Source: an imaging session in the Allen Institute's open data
# A motor cortex neuron that earned water by doing what it did at rest

For 21 minutes, one excitatory neuron in a mouse's motor cortex controlled a water port. It earned 69 rewards in 111 trials, and its activity climbed before them, which looks like skilled control. Yet the neuron had been firing much the same long bursts before the task began, and those resting bursts would have earned about as much water. The start cue did not recruit it. Drinking, which quietened many cells around it, did not stop it.

Its neighbours were the ones that followed the task. They responded when the port moved and changed state when water arrived, and a few switched on as licking ended. The session shows a circuit that registers the consequences of one cell's firing, with little sign that it has taken charge of that firing. In a short rest after the task, the conditioned neuron's signal was about 80% higher than before, for reasons that remain open.

## The circuit and the task

Excitatory cells in layer 2/3 of motor cortex combine sensory, thalamic and frontal input, excite one another, and drive the deeper cells that send commands out of the cortex. A brain–computer interface tests whether reward can single out one of these cells and make it fire on demand. Often it can. In a study of this task, conditioned neurons roughly doubled their activity within 40 trials while most surrounding cells changed little (Daie and colleagues, 2026, bioRxiv preprint). That protocol deliberately picks very active neurons that respond weakly to the start of a trial, so this cell is unlikely to be typical.

Here a four-month-old female mouse carried the calcium indicator jGCaMP8s in her excitatory neurons. One plane of primary motor cortex, 155 µm deep, was imaged 58 times a second. Each trial began with the port withdrawing and a tone. Whenever the conditioned neuron's brightness exceeded a threshold, the port stepped closer, faster for a brighter signal. Thirteen steps within ten seconds brought it within reach, and a lick released water. The next trial then waited until the neuron fell quiet. About four minutes of rest were recorded before and after the task, the first shortly after 20 minutes of optical stimulation of cells in the field. The mouse's earlier training is not documented, but she knew the port well, licking a median of 0.10 s after it arrived.

The "neighbours" below are 189 other active sources in the field. They are called cells, though only about 30% were classed as cell bodies and many may be dendrites. The conditioned neuron's activity is given as ΔF/F, its fractional rise above baseline brightness. The neighbours' activity is given in standard deviations (SD) of each cell's own signal. Neuropil is the mesh of axons and dendrites between the cells. Its glow contaminates each cell's signal, so a stricter correction for it is quoted where that changes the answer. All measurements come from this one session.

## The conditioned neuron brought its bursts with it

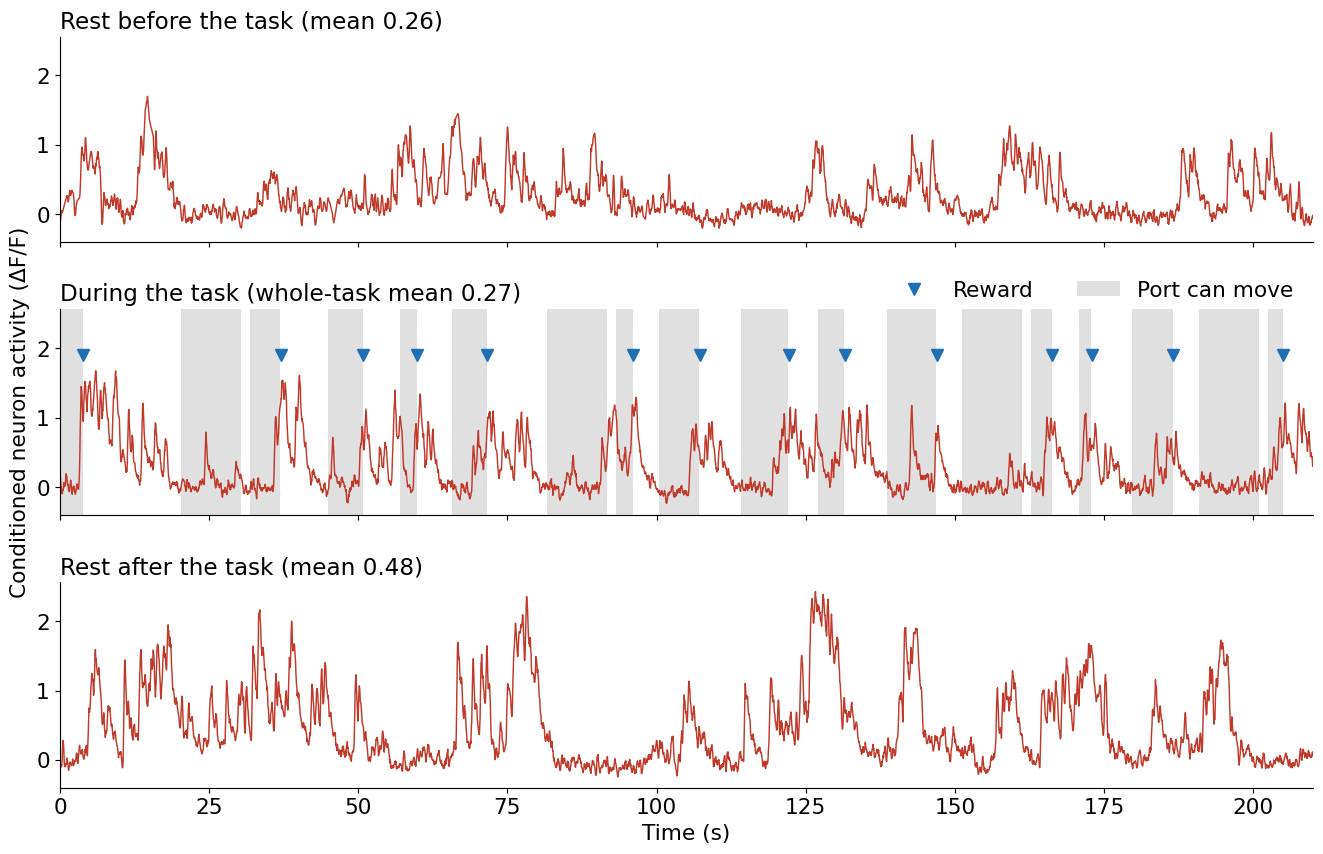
At rest the neuron alternated between near silence and episodes of repeated calcium transients. These bursts, counted when ΔF/F exceeded 0.5 and ended by a second of quiet, came 4.9 times a minute. They lasted a median of 3.0 s, peaked at 1.08, and filled 36% of the time. During the task they came 5.6 times a minute, lasted 3.1 s, peaked at 1.06, and filled 38% of the time. Mean activity was 0.26 at rest and 0.27 in the task.

The neuron started the task slightly above its resting level and did not build on that. It averaged 0.31, 0.26 and 0.24 in successive thirds of the task. A second measurement of the same cell, with a different outline, changed little.

Its resting activity was enough to explain its earnings. Over the last 90 trials, when the rules were constant, the mouse succeeded on 54%. The earlier resting activity, played through the same rules at the same brightness, would have succeeded on 57%. That estimate is loose, about 39–75%, because it rests on four minutes, so modest learning could be missed. Moving the real trials to random nearby times gave 59%, so the timing of the bursts added nothing detectable either.

One result points toward learning. Activity in the last second before reward grew over the session (rank correlation 0.31). But success came to require larger bursts, as the next section shows, so successful trials would show this trend even in an unchanged cell.

One possible reason for the lack of change is that there was little to teach. The threshold sat at the neuron's median resting brightness, so ordinary bursts moved the port by design. Under the easy opening settings, 20 of the first 21 trials were rewarded. Reward then does little to distinguish a useful brain state from any other.

## Success fell because the cell dimmed

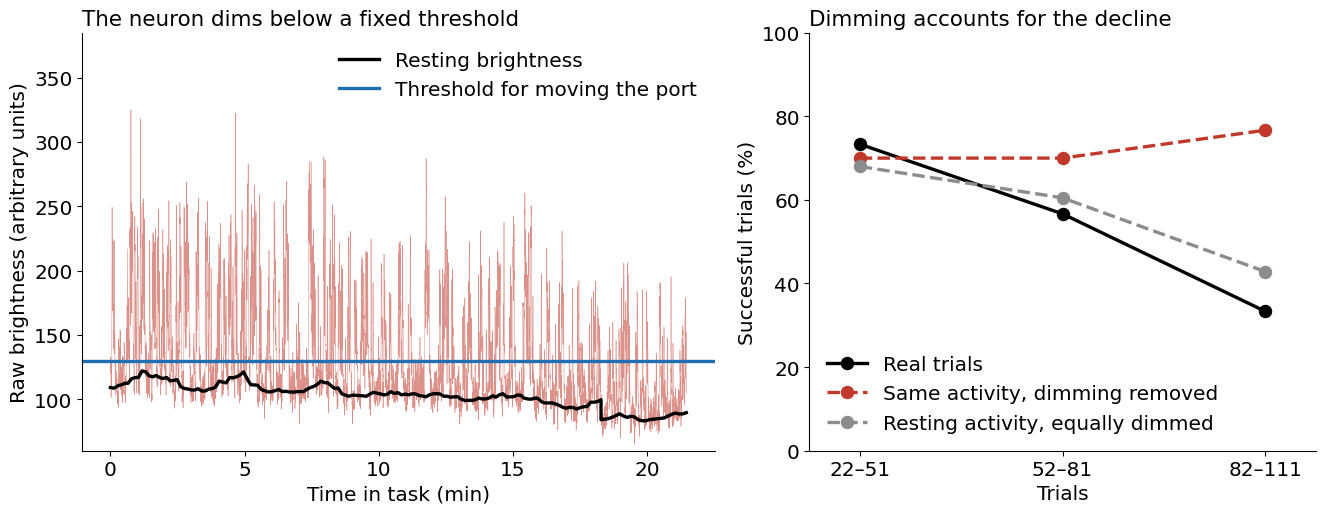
Within the first four minutes the interface was made nearly six times less sensitive. The settings then stayed fixed, yet success fell from 73% to 57% to 33% across three blocks of 30 trials. A tired or sated mouse would be the usual explanation. This mouse, however, collected every available reward, and her delay to lick was 0.10 s early, midway and late.

What changed was the neuron's baseline brightness, which fell by 24% while the threshold stayed put. At first the cell had to brighten by 15% to move the port. By the end it had to brighten by 51%. The port's rule, applied to the recorded signal, reproduces 87 of the 90 outcomes. With the dimming removed, the same activity would have succeeded on 70%, 70% and 77% of trials.

The probable cause is a slow shift of focus, since over the same period some neighbours brightened and others dimmed. An abrupt drop of about 7% across the field at 18 minutes added to it. For the circuit, this was an unplanned test: the same burst bought less and less movement. The neuron did not compensate by becoming more active.

## The cue did not call up the bursts

The start of a trial did reach this patch of cortex. It excited 45 of the 189 neighbours (18 under the stricter correction) and suppressed 11. The neuropil began to brighten as the port withdrew, just ahead of the tone.

The conditioned neuron showed no reliable response, and may have been chosen for that. When quiet, it started 0.10 bursts per second in the first two seconds after the tone, not significantly below its resting rate of 0.15. Later in the trial the rate was 0.21 (p = 0.005 against the early rate). That rise came mostly after failures: the later rate was 0.36 if the previous trial had failed and 0.15 if it had been rewarded (p < 0.001). Time since the last burst did not explain this. It hints that the task did reach the cell, perhaps through arousal after a missed reward.

The neighbours did not build up toward a burst, which in this task is the action. Their joint pattern in the preceding second could not reliably distinguish a coming burst from continued silence. It scored about 0.5–0.55 on held-out data, where 0.5 is chance and 1 is perfect. Just after burst onset, with the port moving, it scored 0.87.

If anything, the tissue went slightly quieter first. In the half second before a burst, the neuropil was 0.8% dimmer than at other quiet moments in the trial (p = 0.02), about a third of its usual fluctuation. A similar dip preceded bursts in the first rest period, though not in the second.

One guess is that this neuron is held down by the inhibition that accompanies local activity, and escapes when that activity subsides. Its drive could equally come from cells outside the imaged plane. Daie and colleagues found that learning rerouted preparatory activity toward the cells that control the conditioned neuron. Little such lead-in was visible here.

## The neighbours answered the port

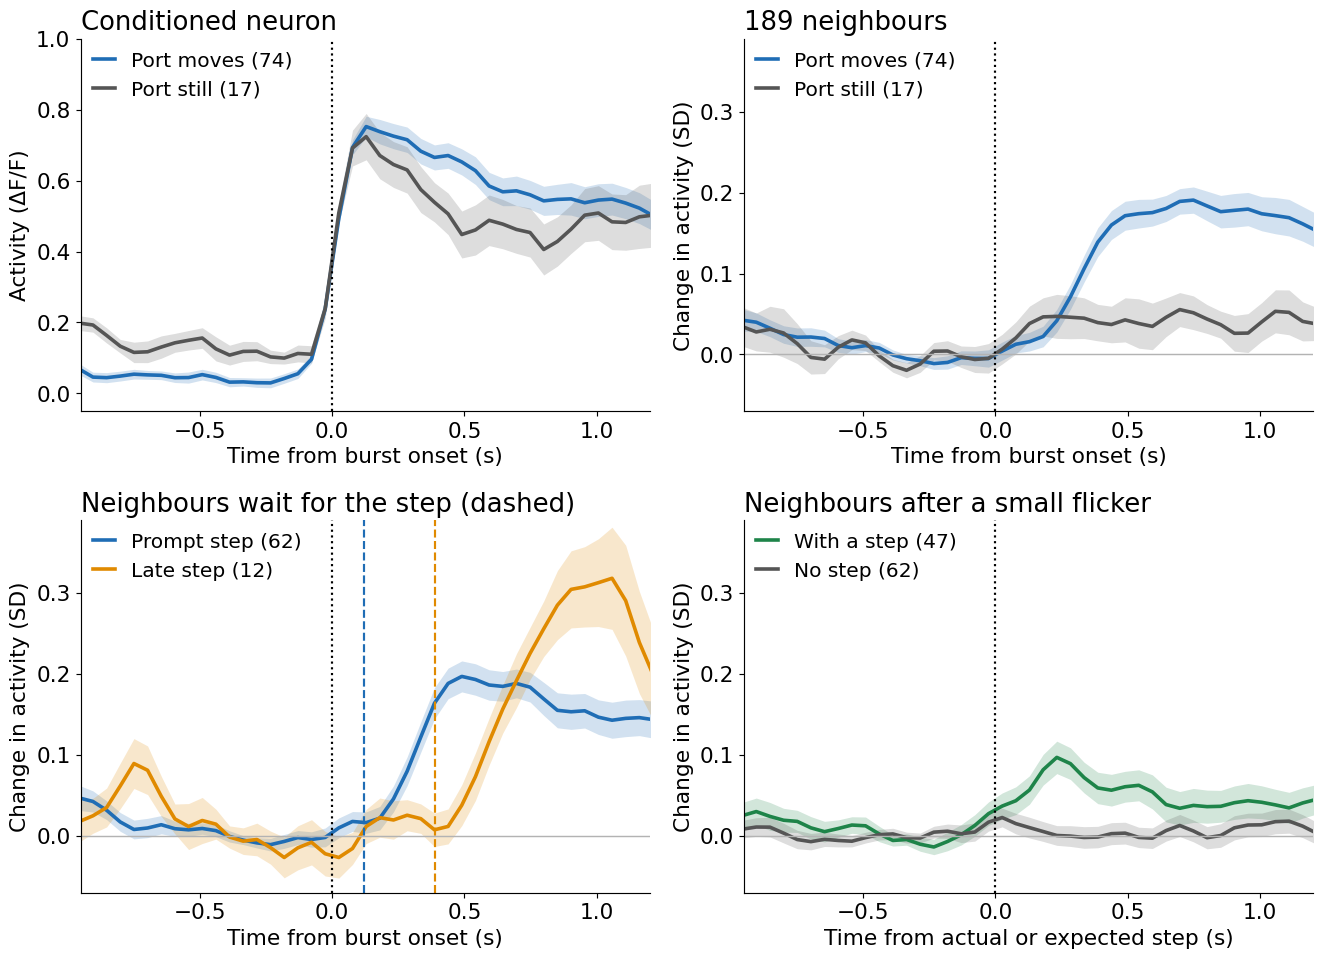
In the second around the port's arrival, 78 neighbours (41%) were more active than while the mouse waited, and about 50 were under the stricter correction. Averaged around reward, these cells and the conditioned neuron rise together, like an ensemble issuing a command. The order of events says otherwise. The conditioned neuron rose first, the port took its first step 0.13 s after burst onset, and the neighbours reached half of their rise at about 0.3 s. On 12 bursts the first step came late, at about 0.4 s, and the neighbours waited until 0.65 s. Either way they followed the step by about 0.2 s.

The task also separated bursts from port movements. After 74 bursts that moved the port, the average neighbour rose by 0.16 SD. After 17 bursts that left it still, mostly between trials, the rise was 0.04 SD. The difference survived allowing for burst size (p < 0.001), although it shrank under the stricter correction (0.07 against 0.02 SD, p = 0.03). It was sharpest in the cells most active during the approach, chosen on separate trials: 0.41 SD with movement and 0.06 SD without.

The converse held too. On 47 occasions a small flicker in the conditioned neuron produced a step without a full burst, and the neighbours still rose, by 0.07 SD (p < 0.001). Equally large flickers without a step left them unchanged. At rest, bursts brought no significant rise in the neuropil, compared with 3.6% when they moved the port. Over the whole task, no neighbour's correlation with the conditioned neuron exceeded 0.21.

Much of this neuron's apparent influence on its circuit therefore seems to travel outside the brain. The cell moves the port, the mouse senses the port, and the cortex responds. Consistent with that, 33 of the 45 cells excited at trial start, when the port withdraws, were also excited by its approach. In the published setup, a pole on the port touches the whiskers. These cells may report touch or sound, or they may drive the mouse's reaction, such as whisking or preparing to lick. Without measurements of body movement these cannot be separated.

## Drinking quietened many cells but left the bursts running

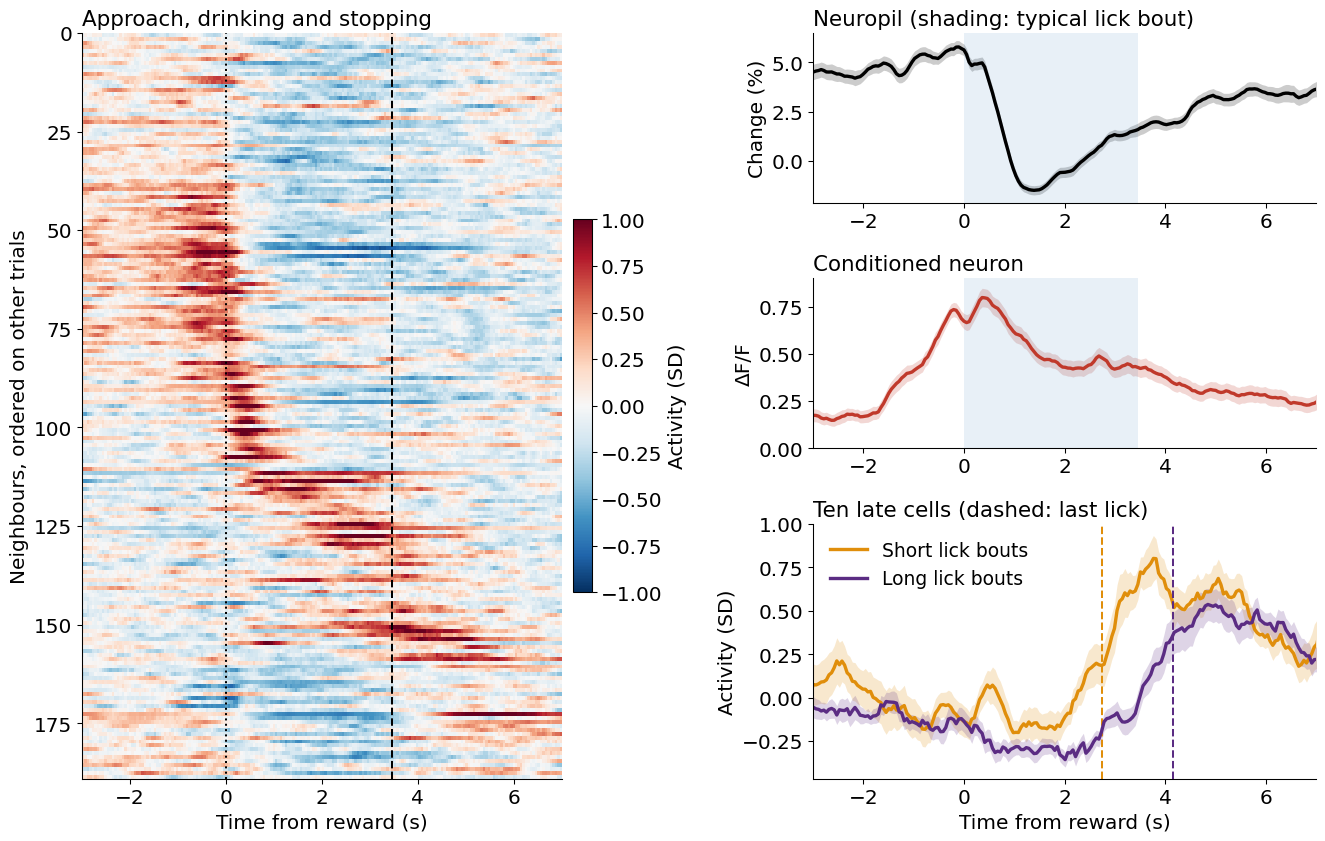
Water set off a bout of licking that lasted a median of 3.5 s, at about 6.6 licks a second. The neuropil dimmed by about 8% from its peak, reaching a trough 1.4 s after reward. It fell on 67 of the 68 rewards for which the whole field was available.

Compared with the waiting period, 79 neighbours (42%) were suppressed during drinking and 34 (18%) were excited. Under the stricter correction the groups were about equal, at 46 and 45, so the excess of suppression is largely something the cells share with the surrounding tissue. It is unlikely to be only the brain moving with each lick. The dimming developed over a second and began to recover while licking continued. Distinct calcium transients also became rarer, by about a quarter overall and by about 80% in the suppressed cells. A plausible mechanism is that this region serves the movements and attention of waiting, and loses that drive once the mouse settles to drink.

The conditioned neuron carried on. Reward typically arrived 1.3 s into a burst, and the burst continued for another 4.6 s. This could be mistaken for a reward response, but the resting data show that none is needed. One to three seconds after real rewards, its activity was 0.48. After the 14 moments in the first rest period when it would have earned a reward, with no water given, its activity was 0.46.

The bursts thus seem to run their own course, perhaps sustained by the cell's membrane properties or by a slow input that drinking does not interrupt. This was costly. Of the neuron's above-threshold signal, 79% came when it could not move the port, and lingering activity delayed the next trial by a median of 2.0 s. Daie and colleagues also saw conditioned activity linger after reward, as a by-product of learning. In this cell the tail was there beforehand.

## A few cells switched on as drinking ended

Ten neighbours, only two of them classed as cell bodies, were picked for being most active about four to five seconds after reward. They were quiet through early drinking, and as a group reached half of their rise within about half a second of the last lick on half of the trials.

Picking late cells guarantees a late rise, but their timing also followed the mouse's behaviour. Each extra second of licking delayed them by 0.6 s (95% interval 0.4–0.8; rank correlation 0.54 over 68 rewards). The port's withdrawal does not explain this, because the relation was stronger, at 0.72, in the 42 trials where the port stayed in place well after licking stopped.

A pure response to the last lick would shift by a full second per second, and these cells often began rising while the tongue was still working. They may track something that leads to stopping, such as the drop running out, or a swallow or change of posture. They might also be rebounding from inhibition. Cerebellar Purkinje cells are known to ramp before lick bouts end (Gaffield, Sauerbrei and Christie, 2022, eLife), and the cerebellum reaches motor cortex through the thalamus. That route is a candidate, untested here.

## The neighbours kept their roles

Of 81 cells that distinguished the approach from drinking in the first half of the session, all preferred the same phase in the second. Across all 189 cells, the strength of that preference correlated at 0.77 between halves (0.62 under the stricter correction), and its average size in the selective cells did not shrink. There was some slow change. Interleaved trials agreed better, at 0.91, and the first and last thirds agreed less, at 0.67. The shifting focus could account for part of this. Activity just before reward rose over the session in about as few cells as it fell, ten or fewer each way, so there was no broad recruitment.

Rest shared only part of the task's structure. Among 22 sites tracked live through all three periods, pairs that fluctuated together in the task tended to do so at rest. The two patterns correlated at 0.31 for the first rest and 0.48 for the second, where chance reached about 0.14. Across the wider field, where outlines matched poorly between periods, the figure was only about 0.08. The average tracked pair was barely correlated at rest (0.01) and more so in the task (0.05), an excess shared entirely with the neuropil. Common input from port movements and drinking probably supplies most of the coordination seen during behaviour.

## The largest bursts came after the task

In the rest period that began about two minutes after the last trial, the conditioned neuron's mean activity was 0.48, up from 0.26. No equally long stretch of the task had exceeded 0.35. Bursts were no more frequent, at 4.3 a minute, but their median length grew from 3.0 to 5.7 s and their peak from 1.08 to 1.68. The change was fairly selective. The median change at the other 21 tracked sites was zero, although one rose about as much as the conditioned neuron.

It is tempting to read this as a delayed effect of 69 pairings of burst and water, perhaps a gain in excitability that was masked while the mouse was engaged. The evidence is thin. There were only 18 bursts before and 15 after, and the 95% interval on the increase runs from 0.03 to 0.39. The cell's baseline brightness had partly recovered, so the focus had probably moved again. In the next recording, made during optical stimulation of cells in the field, its activity was back at 0.28.

A simpler guess is a passing change of state in a watered mouse with nothing left to do. Comparing rest after conditioning with rest after the same amount of free water would tell the two ideas apart.

